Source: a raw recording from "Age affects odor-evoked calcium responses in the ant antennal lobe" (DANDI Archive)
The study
The authors image odour-evoked calcium in the antennal lobe of living clonal raider ants (Ooceraea biroi), asking whether odour coding differs between young, nurse-like ants (about two weeks old) and older, forager-like ants (about two months old). Ants received five general odorants, two alarm pheromones or paraffin oil solvent, with odours at 3% or 48%.

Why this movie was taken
It is one recording of that collection, not chosen for what it shows: an 18-day-old worker (clonal line B; ie1-DsRed, ObirOrco-QF2, 15xQUAS-GCaMP6s) given 48% ethylpyrazine, a general odorant, triggered from 2.4 to 7.4 s. GCaMP6s reports calcium in Orco-positive olfactory sensory axons in the glomeruli. Two-photon, right antennal lobe; up is lateral, right anterior. Top row: mean of 4 planes 25-70 µm deep; bottom: 4 planes 85-130 µm deep. Left: fluorescence. Right: dF/F against the first 3 volumes (dark grey no change, brighter a rise, black a fall). 40 volumes, 1.21 s apart, 0-47.18 s; 0.385 µm per pixel. Only 8 of 33 planes are used, so some glomeruli are missed. Aligned in x and y only: depth shifts can cause flicker or mottling, bleaching slow dimming; rows have separate fluorescence contrast.

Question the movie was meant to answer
Does calcium in the glomeruli change around the odour stimulus, and if so where, when and for how long?

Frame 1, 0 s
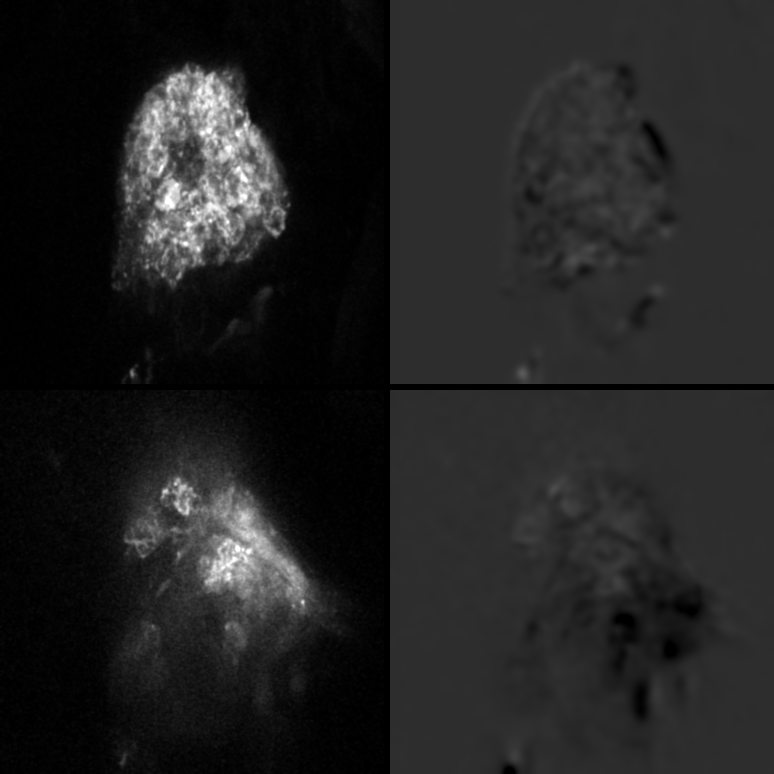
The Orco-positive olfactory sensory neurons of this young worker end in the antennal lobe, where their axons form glomeruli, tangles of terminals contacting projection neurons and local interneurons. In insects generally, neurons expressing the same odorant receptor converge on the same glomerulus, so an odour is read as a combination of active glomeruli. Odorant binding opens receptor–Orco channels in the antenna, spikes travel down the axons, and calcium enters the terminals through voltage-gated channels. GCaMP6s reports that presynaptic calcium, not the output of the projection neurons. Ethylpyrazine at high concentration will test which glomeruli are recruited and for how long.

The lobe is now at rest, 2.4 s before the odour trigger. In the shallower planes, axon terminals pack the lobe with tightly abutting glomeruli; deeper down, a few separate glomeruli lie beside a bright, streaked band along the anterior side, probably sensory axons entering from the antennal nerve. This brightness reflects reporter abundance as well as resting calcium, so it does not identify active glomeruli. The dF/F map shows no distinct glomerular rise. Dark patches at the anterior edge and in the deeper, medial part are more likely tissue movement than inhibition, since this volume itself contributes to the baseline.

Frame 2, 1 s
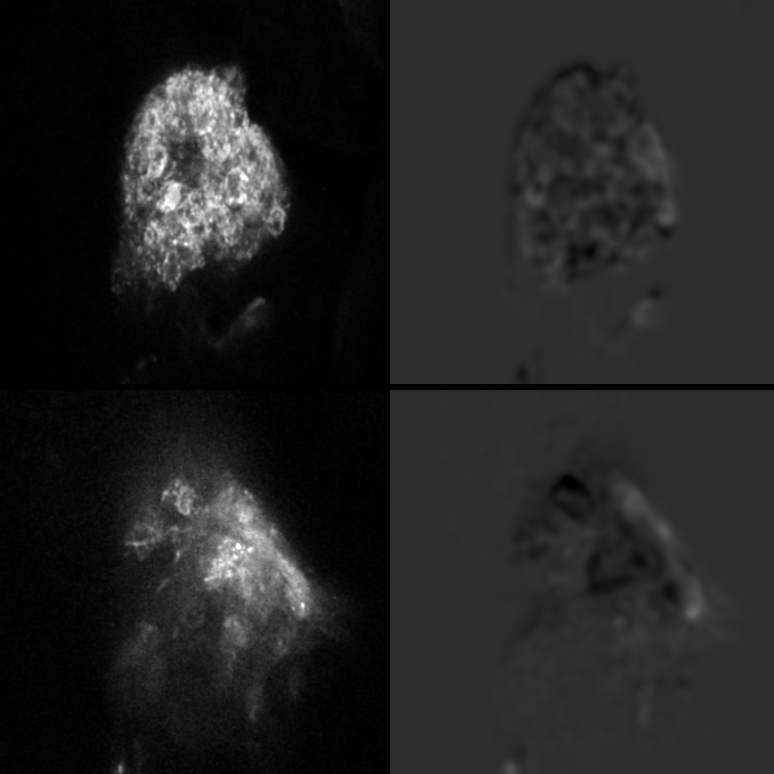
The sensory terminals are still without odour, about 1.2 s before the trigger, and nothing here looks like a glomerulus becoming active. The lobe has more likely shifted slightly in depth, perhaps pushed by haemolymph pumping or by muscles of the gut or antennae. In the deeper planes the probable axon band along the anterior edge brightens as a thin strip, while the lateral glomerulus and the rim of the large central one darken. The shallow lobe turns finely mottled, and its anterior margin reverses from dark to slightly bright.

Spontaneous firing in the incoming axons could also raise calcium in the band, but a paired gain and loss along tissue borders, with no glomerulus filling in as a whole, fits movement better. This supports the earlier reading of the dark patches as displacement rather than inhibition. It also sets a test for the odour: a real response should fill whole glomeruli and persist across volumes.

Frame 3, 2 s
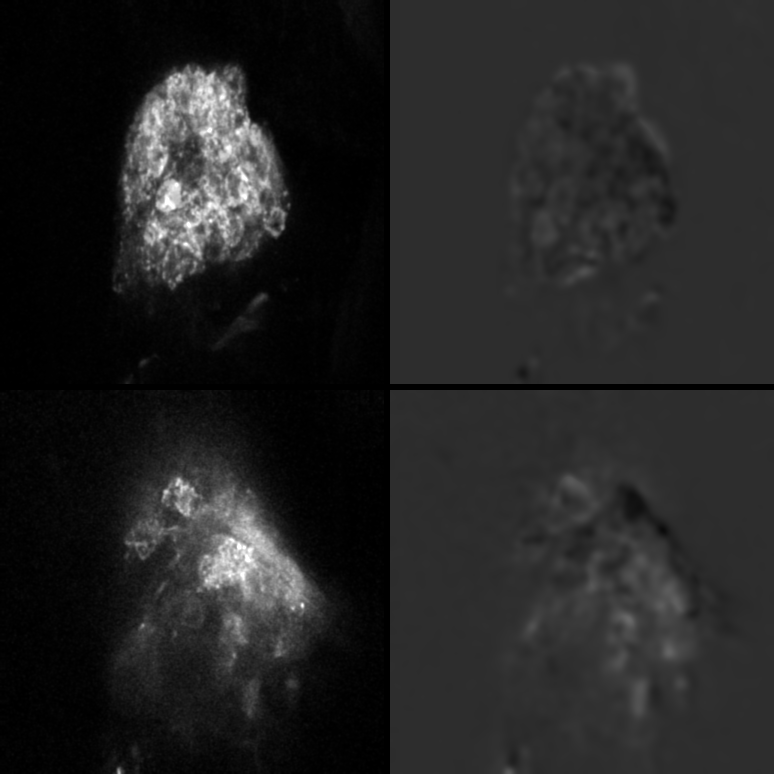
The sensory terminals still show no recognisable odour response. This volume falls right at the 2.4 s trigger, and the odour still has to reach the antenna, open receptor–Orco channels and send spikes to the lobe. The deep lobe instead reverses its previous pattern: the outer edge of the probable axon band goes from bright to dark, while the rim of the lateral glomerulus goes from dark to slightly bright. The central glomerulus looks fuller in raw fluorescence, but its dF/F remains patchy, and faint rises outline streaks and small glomeruli medial to it. The shallow glomeruli stay finely mottled.

Coordinated reversal along borders favours the lobe moving through the focal planes, although the baseline averages these first three volumes, so some reversal is arithmetically forced. A very early calcium rise in the medial glomeruli cannot be excluded; because this volume belongs to the baseline, it would be partly hidden. Persistence in the next volumes would decide.

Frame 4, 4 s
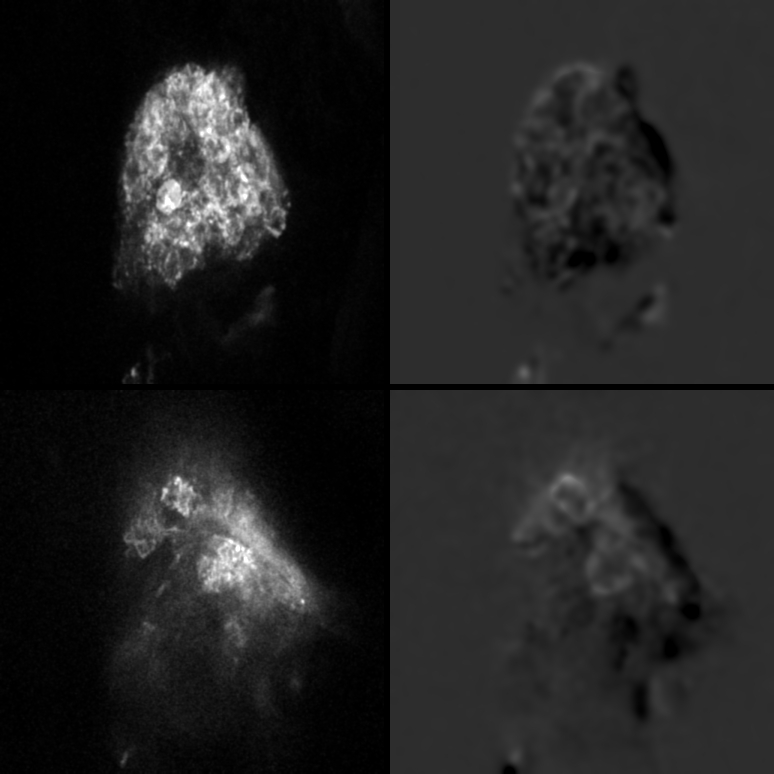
About 1.2 s after the trigger, the odour may have reached the antenna, but no glomerulus shows a clear calcium response; the lobe appears to have shifted further. The medial streaks and small glomeruli that rose faintly in the last volume are now dark, so the possible early response there did not persist. Loss also spreads along the anterior edge at both depths and the medial margin of the shallow lobe, while a strand outside the lobe shows paired gain and loss as it is displaced. This pattern fits movement better than simultaneous inhibition of many axons.

The deep lateral and central glomeruli brighten mainly as rings. Optical planes now cutting them at a wider level would do this. In honeybees, sensory axons end mostly in the glomerular rim, so weak odour-driven calcium could also make a ring, but here labelled terminals appear to fill the interior too. This is the first volume outside the baseline, so true rises are no longer partly hidden; these two glomeruli are worth following.

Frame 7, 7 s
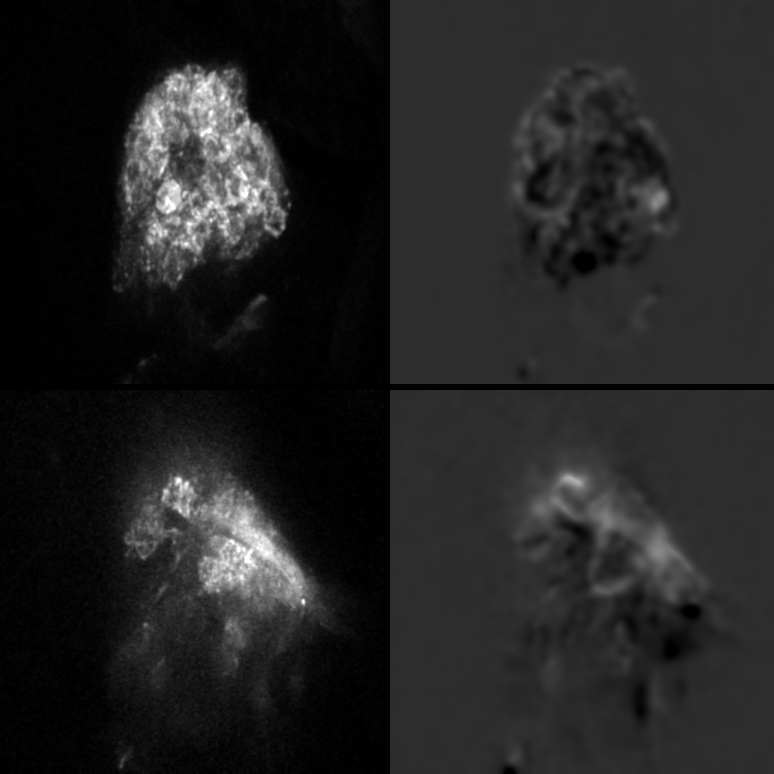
Late in the odour pulse, a few sensory axons may be starting to respond. In the shallow lobe, a compact spot at the anterior margin brightens over successive volumes, forming the best candidate so far for a glomerulus filling with presynaptic calcium. Its slow build-up could reflect odour accumulating at the antenna and calcium adding up in the terminals. In the deep lobe, a patch of the probable axon band beside the central glomerulus also strengthens, perhaps from spike-driven calcium in axons.

Movement still competes with both readings: the dark anterior edge recedes as they brighten, so bright tissue may be sliding back into the planes. The central and lateral glomeruli now look less like responders. The central one keeps a bright rim while its interior falls below baseline, and the lateral one gains mainly along its outer edge, as shifted outlines would. The odour stops just after this volume, so rises that outlast the pulse and then decay in place would favour calcium.

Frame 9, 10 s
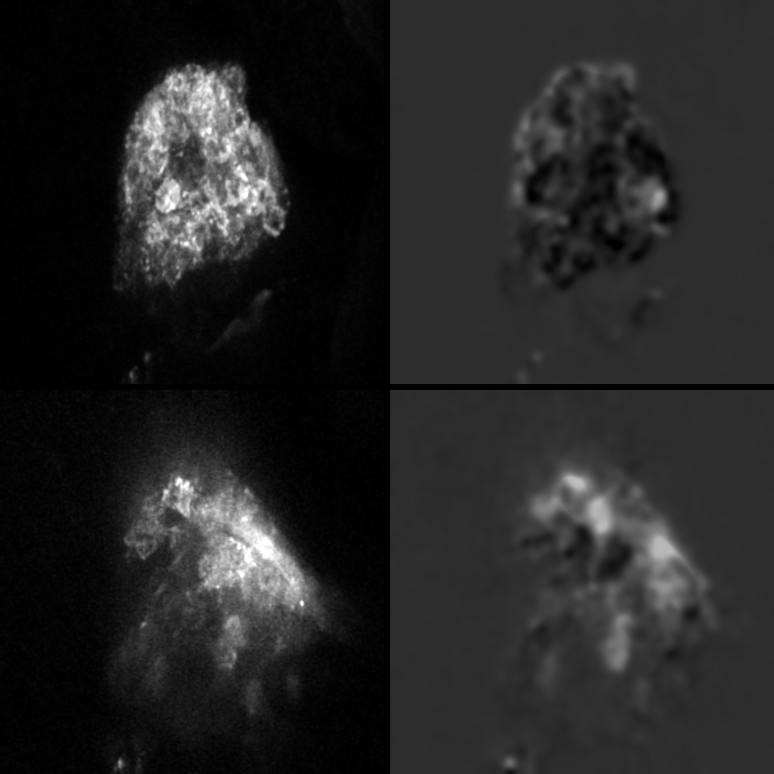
Ethylpyrazine now probably drives calcium into several groups of sensory terminals, which strengthen in place after the odour trigger ends at 7.4 s. The shallow anterior spot climbs from about 60% to nearly 90% above baseline. In the deep lobe, a compact patch between the lateral and central glomeruli doubles from about 37% to 75%, filling in as a glomerulus would, while the patch of the probable axon band and the outer parts of the lateral glomerulus also grow.

The same deep patch lights up at nearly the same time in this ant's second ethylpyrazine recording, while the lobe there barely moves, so calcium explains it better than displacement. Its steep rise comes 5-7 s after the trigger, so odour probably reached the antenna late. Residual odour, continued spiking and GCaMP6s's slow decay could all carry the signal beyond the pulse.

The elongated glomerulus medial to the central one is less certain. It fills as a whole only in the last volume, just as the dark anterior patches shrink and the strand outside the lobe bends, so a depth shift probably contributes. The central glomerulus stays dark inside and still does not look like a responder.

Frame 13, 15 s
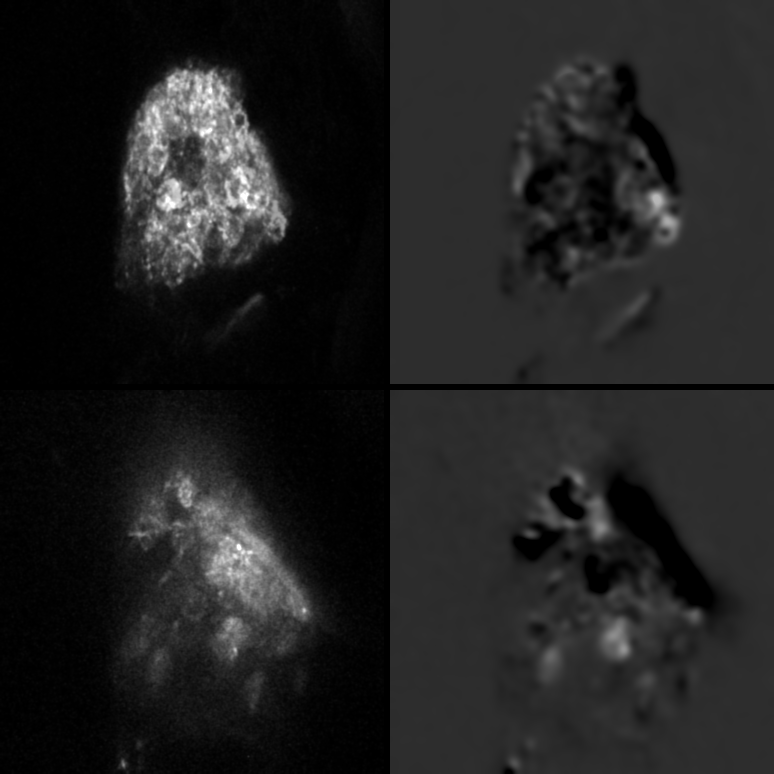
The odour response crests just before the ant's brain jolts. The deep patch between the lateral and central glomeruli peaks at about 90% above baseline from 11 to 13 s, and the shallow anterior spot levels off near the same value, so presynaptic calcium is probably highest 4-6 s after the trigger ended. That is longer than GCaMP6s's slow decay alone should explain; the axons may still be firing to lingering odour. The axon-band patch and the elongated medial glomerulus waver from volume to volume, so displacement probably mixes with any calcium there.

Between 13 and 15 s the lobe moves within a single volume, probably as muscles of the antennae, mouthparts or gut contract. The deep lobe loses its probable axon band, the lateral glomerulus breaks into gains and losses, and the strand outside the lobe straightens. Calcium falling in the axons would dim the band without reshaping its neighbours, so this is displacement, not inhibition. The deep patch drops to about 30%, as it would if the active terminals partly left the planes, while the shallow spot stays bright.

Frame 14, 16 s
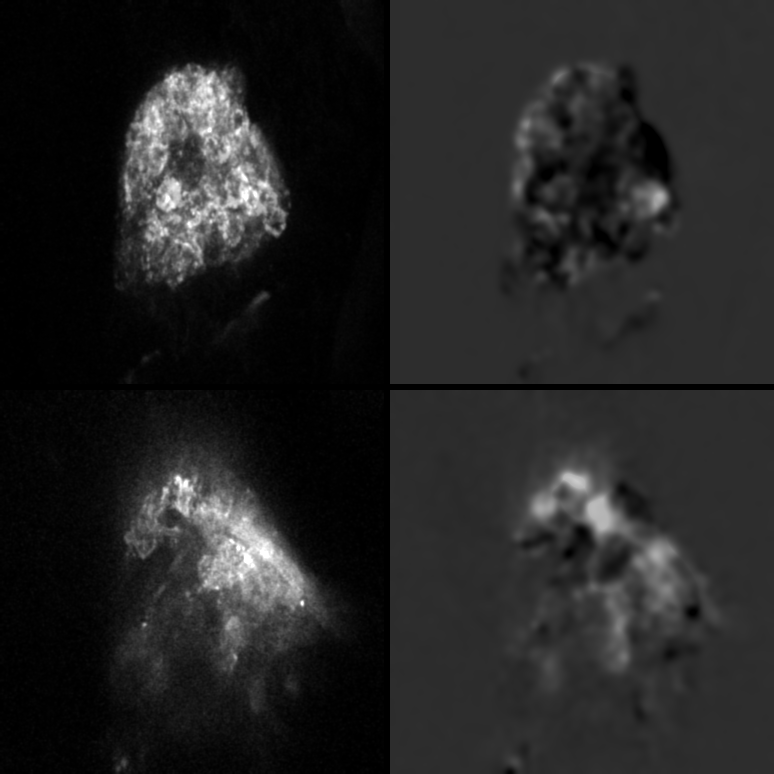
The lobe springs back within one volume, as elastic tissue would once a muscle contraction relaxes. The probable axon band reappears along the anterior edge, the lateral glomerulus regains its shape and the strand outside the lobe shifts again. So fast a return supports displacement, not inhibition, as the cause of the band's loss. The recovery is incomplete: the lateral glomerulus gains on its outer side and loses on its inner side, like a shifted outline.

The deep patch between the lateral and central glomeruli returns to about 83% above baseline, close to its level before the jolt. Terminals whose calcium is still raised, about 8 s after odour offset, would do this when they move back into the planes, perhaps because residual ethylpyrazine keeps them firing. The shallow anterior spot is back at its earlier level, near 87%, after rising slightly during the jolt, while its neighbour toward the anterior tip brightened only then. Both sites remain likely responders, although the spot's brightness also depends on how the lobe is cut.

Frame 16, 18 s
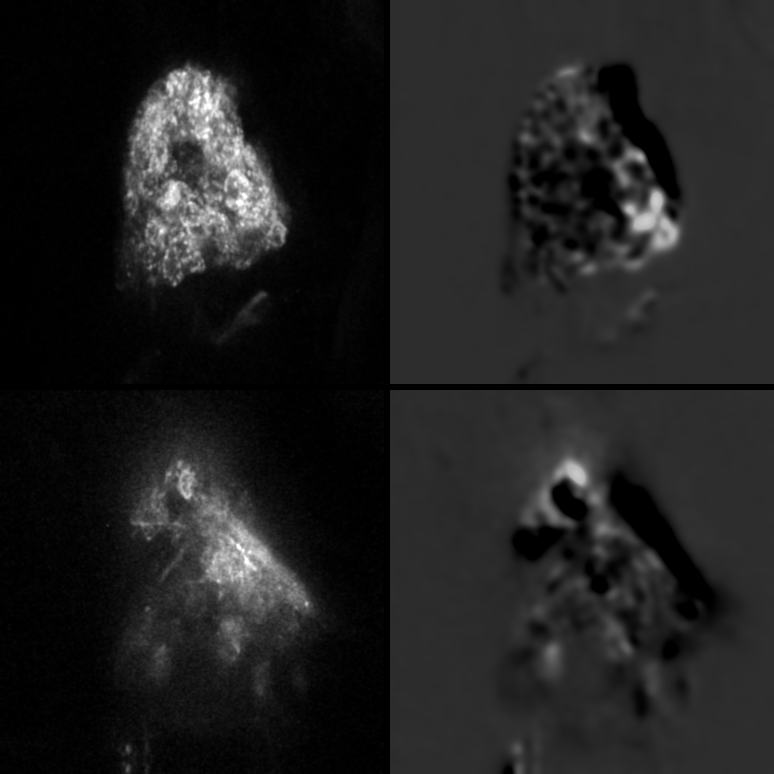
The ant's brain jolts again, probably from another muscle contraction, after settling for one volume. At 17 s the recoil was still completing: the dark anterior edge had nearly cleared and the probable axon band had regained the strength it had at 13 s, as returning tissue would. By 18 s the outer anterior edge is lost as one continuous strip at both depths, and the lateral glomerulus splits into a bright cap and black hollows. Neighbouring axons would hardly fall silent together along one tissue border, so this is displacement, not inhibition.

The deep patch between the lateral and central glomeruli had already eased from about 83% to 67% above baseline at 17 s, perhaps the start of its decay. It now almost vanishes with the shift, which hides those terminals rather than telling us their calcium has fallen. The shallow anterior spot merges into an irregular bright cluster reaching the anterior tip, where a differently cut set of glomeruli appears, so its extra brightness in this volume cannot be read as activity.

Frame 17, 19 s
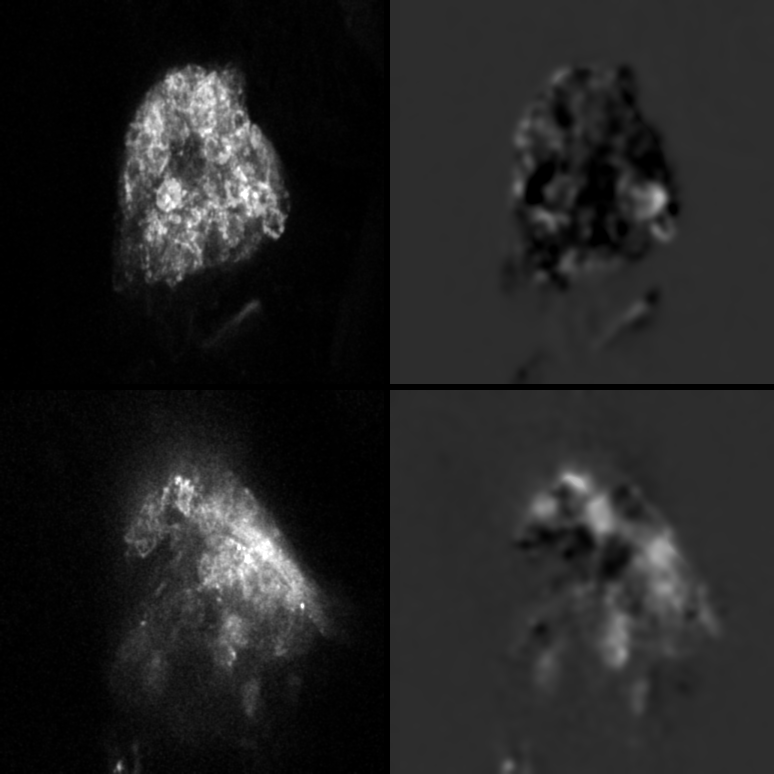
The lobe recoils from its second jolt within one volume, as after the first, which suggests brief muscle contractions that tug elastic tissue. The probable axon band regains fluorescence along the anterior edge of the deep lobe, and the lateral glomerulus loses its black hollows. Axons silenced by inhibition would be unlikely to recover in step with the tissue's shape, so displacement remains the better explanation.

The deep patch between the lateral and central glomeruli, the axon-band patch and the elongated medial glomerulus all strengthen together as they return to the planes. The patch comes back only to about 62% above baseline, against roughly 90% at 11-13 s, as slowly falling calcium would leave it.

In the shallow lobe, the irregular cluster resolves into a compact anterior spot again, while its neighbour at the anterior tip shows only a ring, like a shifted outline. The spot is still near 97%, about 12 s beyond odour offset. Terminals may still be firing there, but a lasting change in the optical cut could add to its brightness.

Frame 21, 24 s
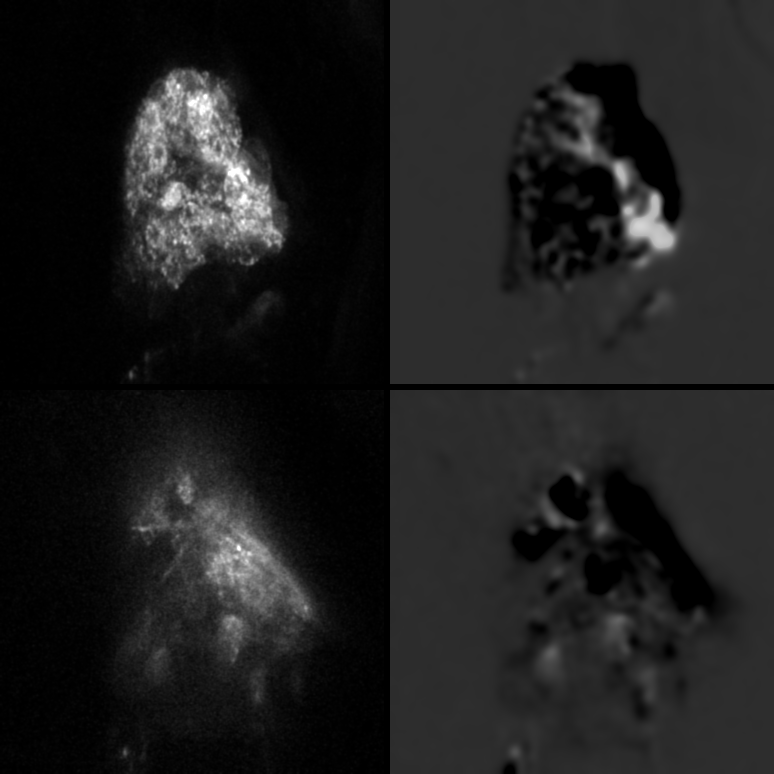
The ant's brain jolts a third time, about 17 s after odour offset, probably from another muscle contraction. Between 23 and 24 s the lobe loses its anterior edge at both depths, the shallow lobe changes outline, and the deep lateral glomerulus gives way to a differently cut structure. Many axons falling silent would not redraw these borders, so this is displacement, not inhibition.

The quieter volumes before it are more informative. The deep patch between the lateral and central glomeruli held at about 50-70% above baseline through 23 s, below its peak near 90%, so its terminals probably still carry some odour-evoked calcium. Its near loss in the jolt reflects tissue leaving the planes. The axon-band patch weakened at 21 s as the anterior edge darkened, then recovered with it. The elongated medial glomerulus faded on its own, from local tilt or calcium decay.

The shallow anterior spot dimmed from about 97% to 78% by 23 s, perhaps the start of its decay, but in the jolt it merges into a bright cluster reaching the anterior tip and cannot be read as activity.

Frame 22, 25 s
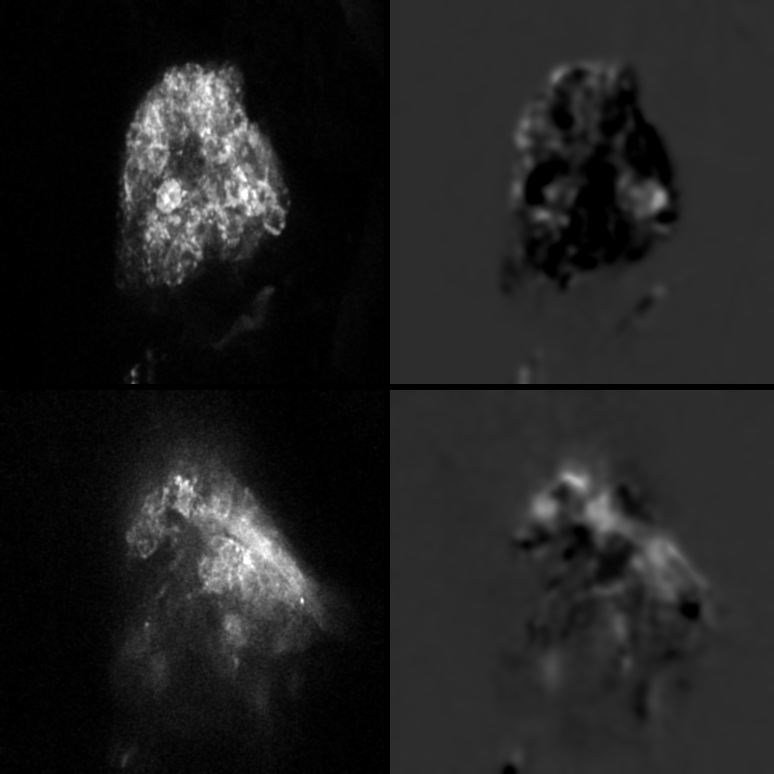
The lobe springs back within one volume for a third time, as elastic tissue would after a brief contraction. Axon silencing would not redraw and then restore these borders. The deep lobe regains its probable axon band and the lateral glomerulus its tangled texture, though with a bright outer cap that suggests incomplete return. The jolts, at about 15, 18 and 24 s, are unevenly spaced, which fits sporadic muscle activity better than a regular heartbeat, although sampling every 1.2 s could hide a rhythm.

The deep patch between the lateral and central glomeruli and the axon-band patch return with the tissue, about 18 s after odour offset. The patch stands near 55% above baseline, roughly 60% of its peak, so calcium in its terminals is probably ebbing slowly. The shallow anterior cluster shrinks back to a compact spot at about 85%, while the glomerulus at the tip is again a ring in raw fluorescence. The shallow interior stays broadly below baseline, and a bright medial glomerulus has a dark crescent beside it, as a displaced outline would; the changing cut and bleaching both complicate the spot's decay.

